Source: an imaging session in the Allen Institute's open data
# A moving eye and a changing state: what makes the middle layers of mouse visual cortex vary

Show a mouse the same film twice and its visual cortex answers with largely different cells. This is easily put down to noise, or to a code that drifts with time. In this mouse, half an hour between two showings made no measurable difference, whereas ten degrees of eye position removed about half of what the two responses had in common. The head was fixed, but the eye wandered far enough to slide the picture across most of the recorded tissue.

The other large influence was the animal's state. Running cut the share of active cells by more than half when the screen was blank, and doubled it when the screen showed photographs.

## The circuit and the experiment

The primary visual cortex holds a map of the retina. Signals from the thalamus arrive mainly in its middle layer, layer 4, where each excitatory cell responds to contrast in a small region, its receptive field. These cells also receive input from neighbouring excitatory cells, from inhibitory cells, and from systems that signal arousal.

The recording covers excitatory cells at a nominal depth of 338 to 418 µm, probably layer 4 and the top of layer 5, in a five-month-old male mouse. The cells made the calcium indicator GCaMP6s, which brightens after spikes, and were imaged six times a second in six planes about 400 µm wide. Many appeared in more than one plane, so 2,327 outlines came down to about 1,260 distinct cells. Below, a cell is called active when its signal stands four noise widths above its usual level, once the glow of the surrounding axons and dendrites, the neuropil, is removed. This favours bursts and misses many single spikes.

For an hour the mouse watched drifting gratings (full-screen or in a 30° patch), small flashed squares, photographs (a set of 118, and twelve in a loop), a repeated two-minute film, and five minutes of plain grey. It had no task. It ran for 29% of the time, mostly in four long spells in which it gathered speed for minutes and then stopped abruptly.

The basic properties were ordinary. Some 36% of cells were tuned to gratings, 45% had a receptive field that the squares could reveal, and 49% followed the film reliably. In all, 81% passed at least one of these tests, each of which about 1% would pass by chance. Only a few percent were active at any moment.

## The eye decides which cells see what

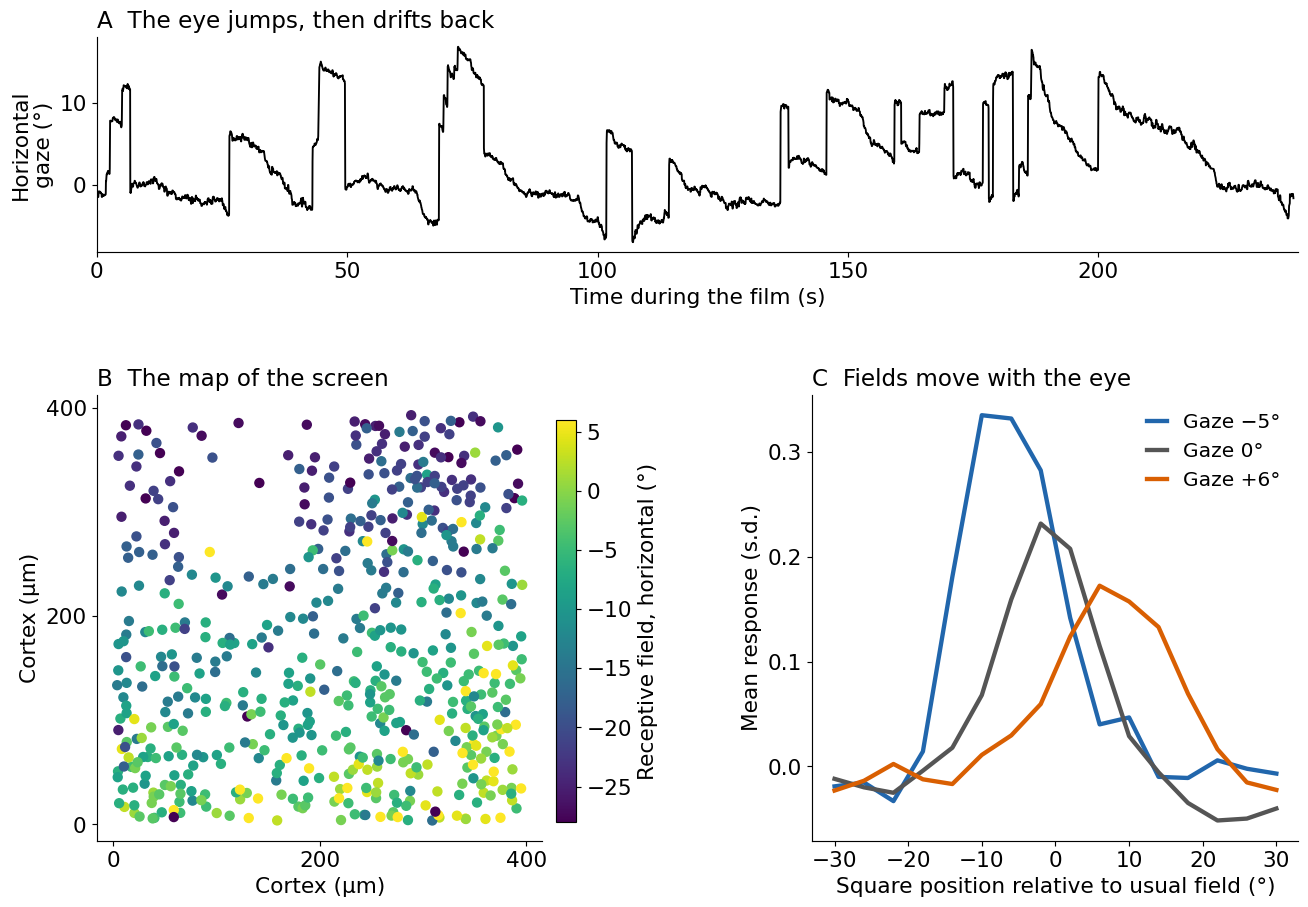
**The picture slides across the cortex.** Receptive fields formed an orderly map, advancing 27° horizontally across the imaged tissue, or about 15 µm of cortex per degree (panel B). Individual cells scattered by about 5° around that trend.

The eye made about seven rapid jumps, or saccades, per minute, typically of 8°, and often drifted back over tens of seconds (panel A). Leaving out the most extreme tenth of the time, gaze ranged over 17° horizontally and roughly 6° vertically. Receptive fields moved across the screen with it (panel C). Degrees of gaze are calibrated here from that very shift, so the data show that the fields follow the eye but cannot test whether they follow it exactly.

Allowing for gaze raised the share of cells with a detectable field from 34% to 45%. Allowing for gaze taken from the wrong moment lowered it to 27%. A typical saccade moves the image about 120 µm across the cortex, and the eye's usual range moves it about 250 µm. The mechanism is simple: these cells are wired to places on the retina, so a fixed spot on the screen is handed to a different set of neurons whenever the eye moves.

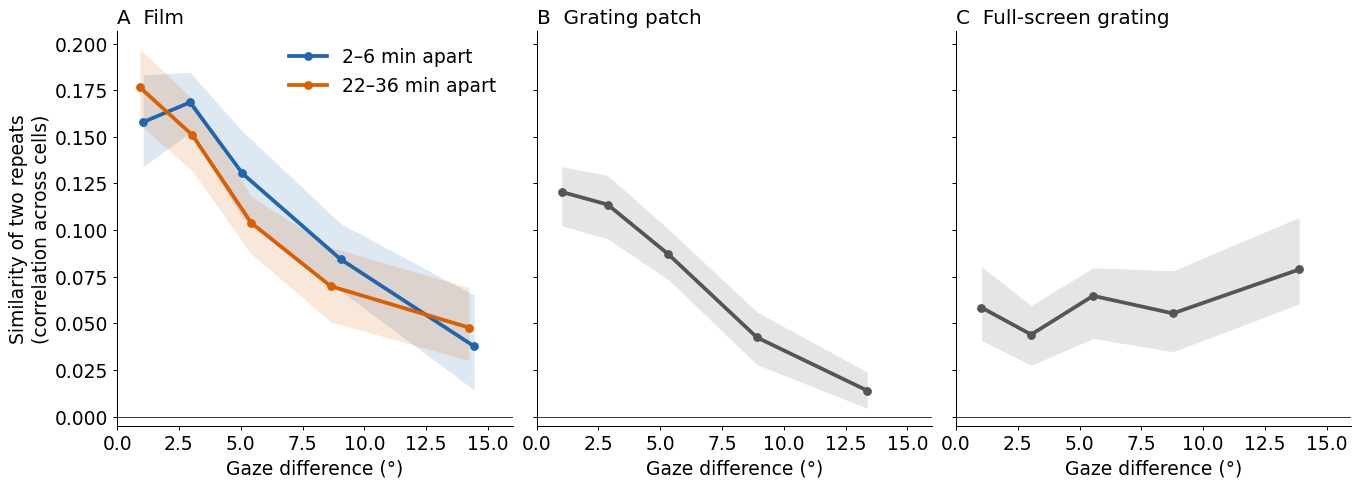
**Repeated stimuli draw more similar responses when gaze repeats too.** The figure shows the similarity of two responses to the same stimulus, as a correlation across all cells, while the mouse sat still; shading marks 95% intervals. For two-second stretches of film, similarity was 0.17 when gaze matched within 2°. It was 0.08 at a difference of 7 to 11°, and 0.04 beyond that. With gaze matched, the response during one showing picked out the correct stretch among 60 in another showing 54% of the time. With gaze more than 11° apart, it did so 18% of the time, still well above the 2% expected by chance.

The grating patch behaved the same way, falling from 0.12 to 0.01, and so did the photographs. Responses to the patch depended so strongly on gaze that the cells alone revealed where the mouse was looking, to about 2° on trials not used to learn the relation, against 3.5° for a blind guess.

Eye movements often accompany arousal and body movement, which could change responses by themselves. Full-screen gratings provide a test, because they look much the same wherever the eye points. Their similarity showed no clear fall with gaze difference (0.06 when matched, 0.08 when far apart). The film effect also survived when pupil size was matched and when the seconds after saccades were left out. Displacement of the retinal image is therefore the likely cause.

Two results limit this account. Matching gaze raised the film's average similarity only from 0.12 to 0.17, which leaves most of a single response unexplained, although some of that is measurement noise. And activity carried a weaker trace of gaze even during full-screen gratings. In the still mouse, predicted and real gaze correlated at 0.44 there, against 0.85 for the patch, and chance could reach about 0.3. On grey, no such trace stood above chance once running, which itself shifted gaze, was left out. The cells may receive an internal signal about eye position. They may equally be seeing the edges of the screen or faint unevenness in it.

## Activity fades in seconds, but the pattern lasts

**The film's pattern did not drift over half an hour.** With the mouse still and gaze matched within 4°, showings 2 to 6 minutes apart had a similarity of 0.165. Showings 22 to 36 minutes apart had a similarity of 0.164, and a loss of more than about 13% is unlikely. The amount of activity did sag, from 4.4% of cells in the first showing to 2.9% in the fourth, but it was back at 3.9% when the film returned after a break.

Other work has found that film responses do drift over weeks (Marks and Goard, 2021), and that changes in behaviour can masquerade as drift (Sadeh and Clopath, 2022). In this mouse, gaze added variation but no trend: without matching it, similarity was 0.12 at both short and long intervals.

A faster decline appeared when twelve photographs cycled in a fixed order every 3.8 seconds. About 10% of cells were active in the first two cycles, and about 4% from the fourth onward. This looks like adaptation, the weakening of responses with repetition. Yet the opening seconds also held six saccades and a wide pupil that then narrowed. On the thirteenth cycle, with the pictures unchanged and only a twitch of the wheel, the eye jumped again and activity returned to 11%. Later saccades had smaller effects.

That single episode does not rule out adaptation, because the jump also moved the pictures on the retina, and much of the rebound came from cells that had been little active at first. My guess is that part of the early decline was the end of an orienting reaction.

## Running separates seeing from not seeing

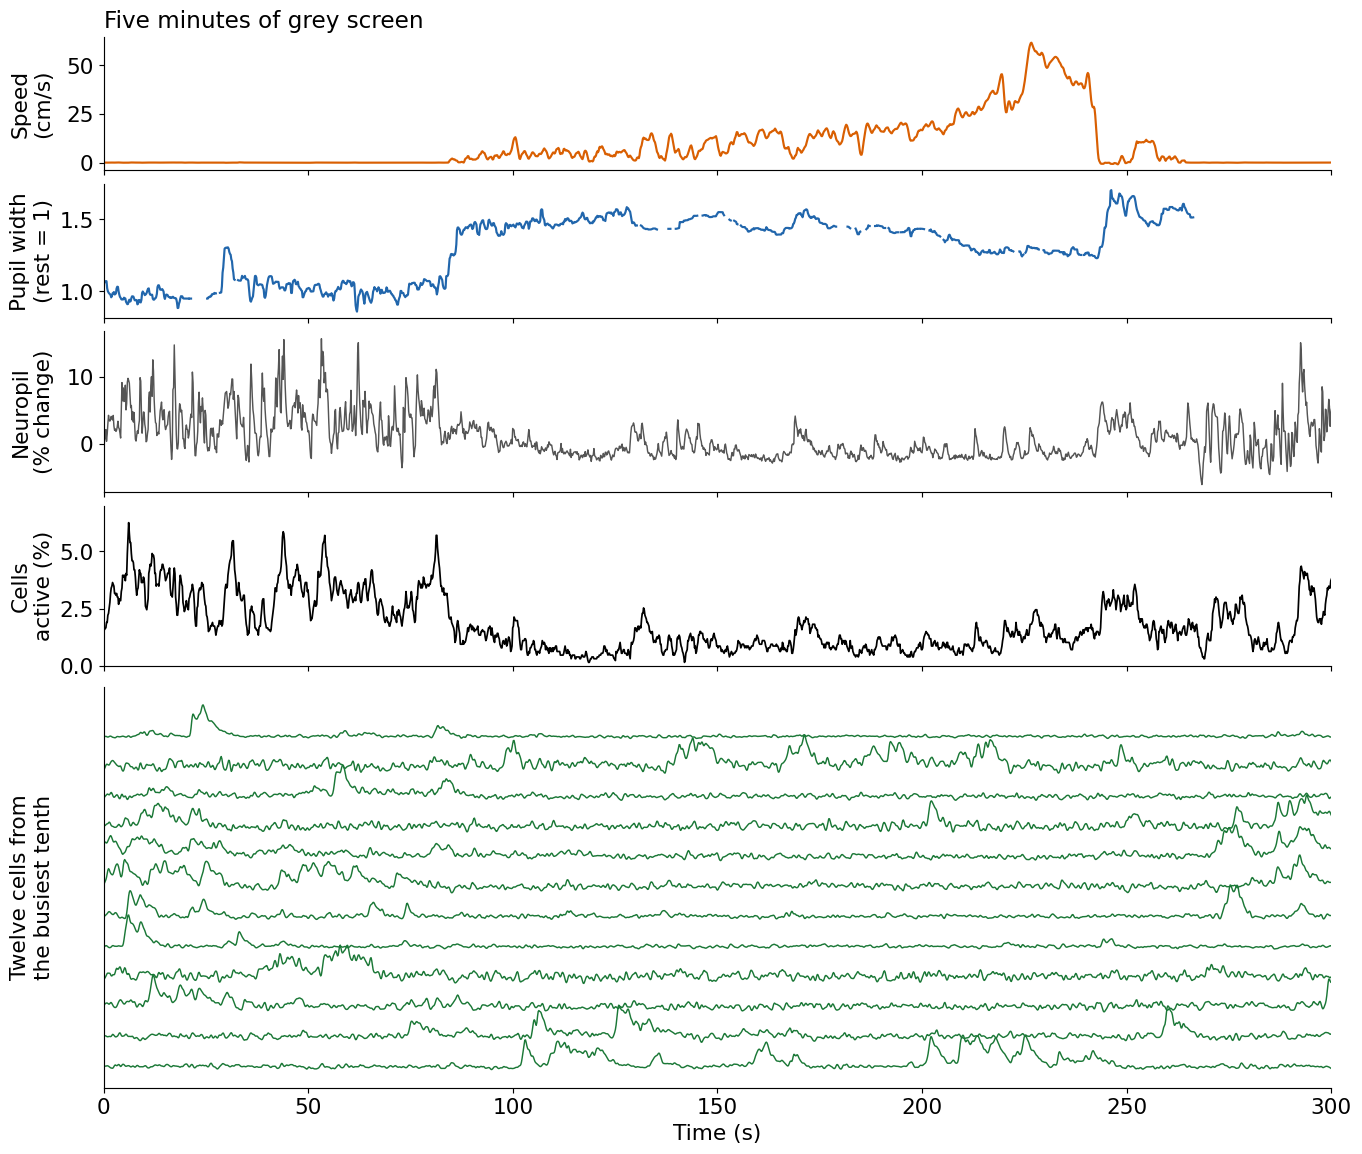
**With nothing to see, running quietened the circuit.** While the mouse rested in front of the grey screen, the neuropil surged irregularly every two to three seconds. The surges spanned the whole field, with opposite edges correlating at 0.8. On average 2.8% of cells were active.

Then the pupil widened by about 44% and the mouse began to walk. The neuropil's fluctuations shrank to a third, and the active share fell to 1.1%. Activity dropped significantly in roughly 30% of cells, and rose in about as few as expected by chance. The mean correlation between pairs of cells fell from 0.021 to 0.006, although this largely reflects the surges, which cannot be cleanly separated from stray neuropil light.

The change behaved like a switch. The active share was 1.0% at a slow walk and 1.3% above 25 cm/s, so a large range of speed added little to the effect of setting off. Movement of the brain is an unlikely explanation, since the signals were calmest during running, and the drop held whether or not neuropil was subtracted. The surges returned once the mouse had finally settled, although the active share averaged only 1.9% in the remaining half minute. Other short rests in front of grey gave 2.2 to 2.7%. All of this depends on one run of about three minutes.

The likely mechanism is the well-known shift from slow, shared fluctuations in quiet wakefulness to a steadier aroused state, in which cells are less often carried over threshold without visual input. Previous reports disagree about the net effect. Ayaz and colleagues (2013) found that running raised spontaneous firing. Shimaoka and colleagues (2018) found that it first depolarises visual cortex and then hyperpolarises it, which would fit a long run like this one.

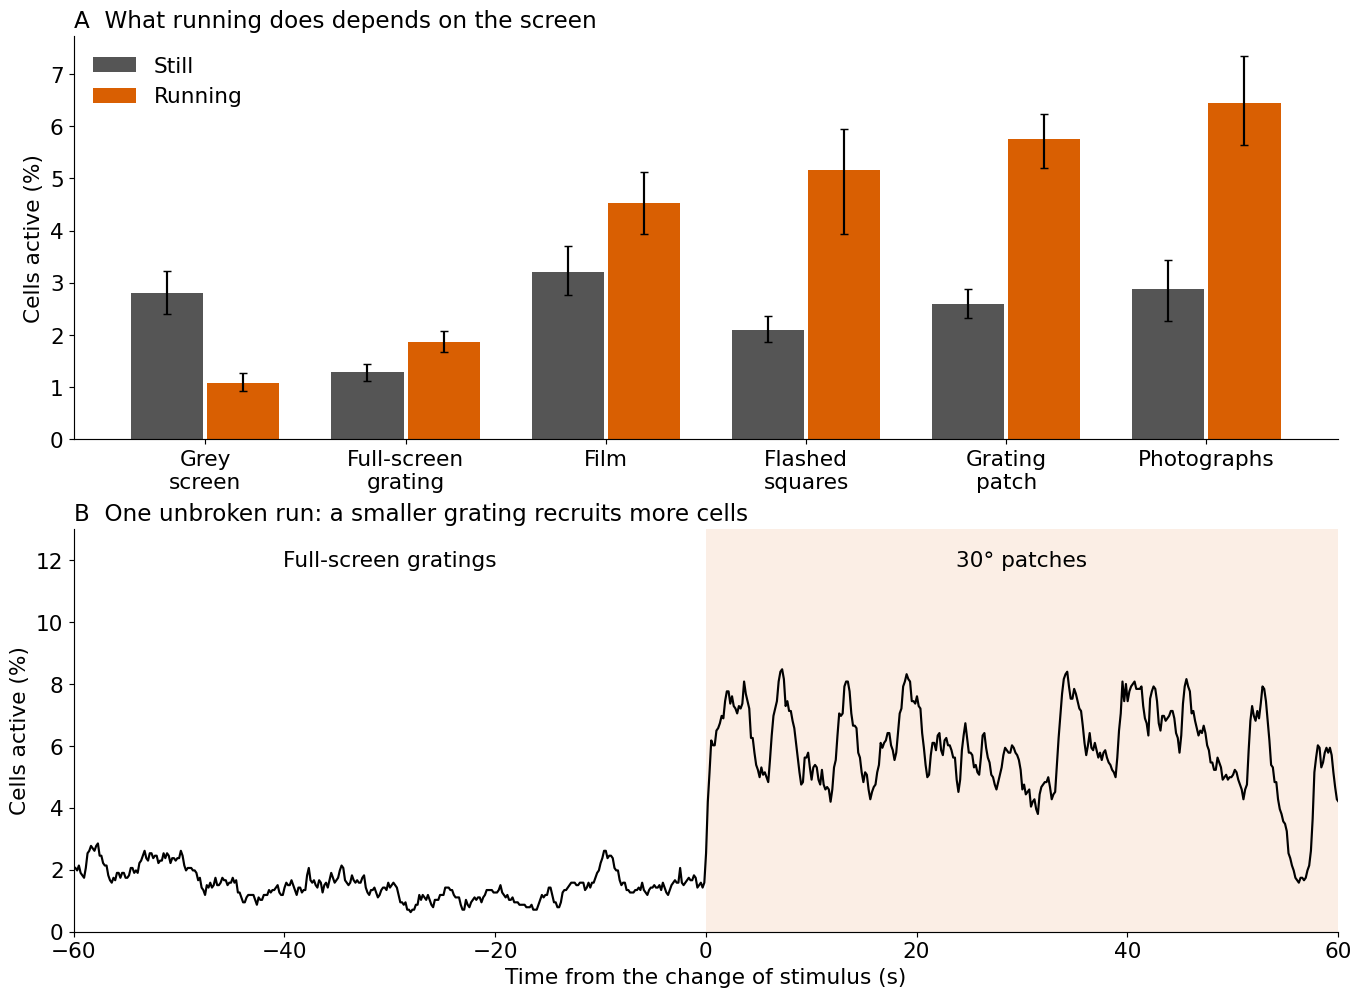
**With something to see, running amplified the response.** In the resting mouse, grey, film, squares, patches and the 118 photographs all kept about 2 to 3% of cells active in the blocks compared here (panel A, with 95% intervals). In these blocks, vision mostly changed which cells were active. The twelve looping photographs, shown straight after the grey and never during running, kept 4 to 5% active, so pictures could exceed grey even at rest.

During running, the share rose from 2.9% to 6.4% for photographs, from 2.6% to 5.8% for patches, from 2.1% to 5.2% for squares, and from 3.2% to 4.5% for the film. Each figure rests on only a few runs, and that for squares on half a minute. Photographs thus recruited six times as many cells as grey in the running mouse, against one to two times as many in the resting one. An estimate of firing that includes smaller events moved the same way but less, falling by a third on grey and rising by about a third for photographs and patches.

These gains remained when gaze was matched, and the responses were more informative. The population identified which of twelve directions a grating moved in on 82% of running trials and 63% of still trials. Similarity between film showings with matched gaze rose from 0.16 to 0.30, though few pairs of showings were both made while running.

The gain may not require locomotion itself. In the still mouse, a wider pupil tended to go with more activity under every kind of stimulus (correlations of 0.2 to 0.5), although its size was measurable only about a third of the time. Under grey there was no clear relation, and the quietening seemed tied to running: in the seconds after the long run ended, with the pupil at its widest, about 2.6% of cells were active again.

An overall rise in excitability cannot explain why running had effects of opposite sign with and without a stimulus. A plausible account is that running strengthens visual input while also raising inhibition, so that driven cells gain and undriven cells lose. Neither input was measured here.

**Large gratings held the circuit down, even during running.** At rest, full-screen gratings left 1.3% of cells active, about half as many as either the patch or the empty screen, although the estimate that includes smaller events hardly differed among the three. By luck, the stimulus changed from full-screen to patch in the middle of one unbroken run (panel B). The active share jumped at once, averaging 1.6% in the minute before and 6.3% in the minute after. Speed also rose, but only gradually. The reverse change, made later at rest, halved the share, so novelty is not the explanation. During running, a full-screen grating raised the population's estimated firing for only about half a second, whereas the patch kept it raised throughout its two seconds.

This is most likely surround suppression, in which stimulation beyond a receptive field weakens the response. It is generally attributed in part to somatostatin-expressing inhibitory cells that pool activity over a wide area. About half of the cells tuned to the patch lost more than half their response when the grating filled the screen. The reverse also occurred: 38% of cells tuned to full-screen gratings lost more than half with the patch, some probably because it missed their fields.

Running has been reported to weaken surround suppression (Ayaz and colleagues, 2013). No such relief was detectable here, although running and resting trials came largely from different parts of the hour. Across tuned cells, enlarging the grating cut the response to the preferred direction by 30% at rest and 42% during running, a difference within the uncertainty. Suppression might persist because running increases the responses of somatostatin cells to large stimuli (Dipoppa and colleagues, 2018). Whether running changes the population's total response to full-screen gratings is unclear. The active share rose from 1.3% to 1.9%, but estimated firing fell by 10 to 20%.

## Which cells act together

**Cells with shared tuning fluctuate together during vision, but hardly at rest.** Pairs with closely matching grating preferences had strong and weak trials together, with a correlation of about 0.18. For pairs with unrelated preferences it was 0.05 or less. Swings between running and rest supplied part of this, since in the still mouse alone the values were about 0.10 and 0.03. Preferences and fluctuations were measured on separate trials, and only in cells far enough apart not to share light.

In the resting mouse facing grey, those same well-matched pairs correlated at only about 0.03, against 0.02 for unrelated pairs. Cells with similar film responses showed an equally slight excess, above chance but small. Resting correlations barely depended on distance, being 0.026 for near neighbours and 0.022 across the field.

Resting activity instead consisted of a weak common pulse and long episodes in individual cells, visible in the green traces of the grey-screen figure. A tenth of the cells supplied 59% of the active time, and 62% of that time came in episodes longer than three seconds, a length that the slow indicator exaggerates. Little suggested that the circuit was replaying its visual patterns. The stronger coupling during vision probably arises because similar cells are driven on the same trials and are scaled together by gaze and arousal, with a possible contribution from connections between them. Only about three minutes of rest were available, so rare recurring groups could have been missed.

**Different kinds of stimulus recruit different, intermingled cells.** Some cells were mostly active during flashed squares and photographs, and others during drifting gratings. The leaning was graded and persistent, correlating at 0.53 between early and late blocks. The quarter of cells that most favoured flashes early on were later active 4.0% of the time under squares and 1.3% under grating patches. The opposite quarter gave 1.2% and 3.8%. Neighbouring cells were no more alike in this respect than distant ones, so each part of the map contains both kinds.

This was only weakly a general division between flashes and motion. The film engaged both groups equally, and so did the late full-screen gratings. A leaning measured with one flashed and one drifting stimulus predicted that for the other two with correlations of only 0.05 to 0.35. Preferences between other pairs of stimuli, even squares and photographs, were nearly as lasting (0.4 to 0.6). Each kind of stimulus probably finds the minority of cells whose selectivity for shape, size and timing it happens to suit.

## What this adds up to

In this one mouse, the middle layers held a stable map of the retina whose output depended in part on two things the stimulus did not specify. Eye position selected the cells that received each part of the scene. Behavioural state set how far their responses stood above the circuit's own activity. Both changed over seconds to minutes, so either could be mistaken for noise or adaptation. An area reading these cells would presumably have to allow for eye position, or pool across the map, to tell reliably that the same scene had returned.

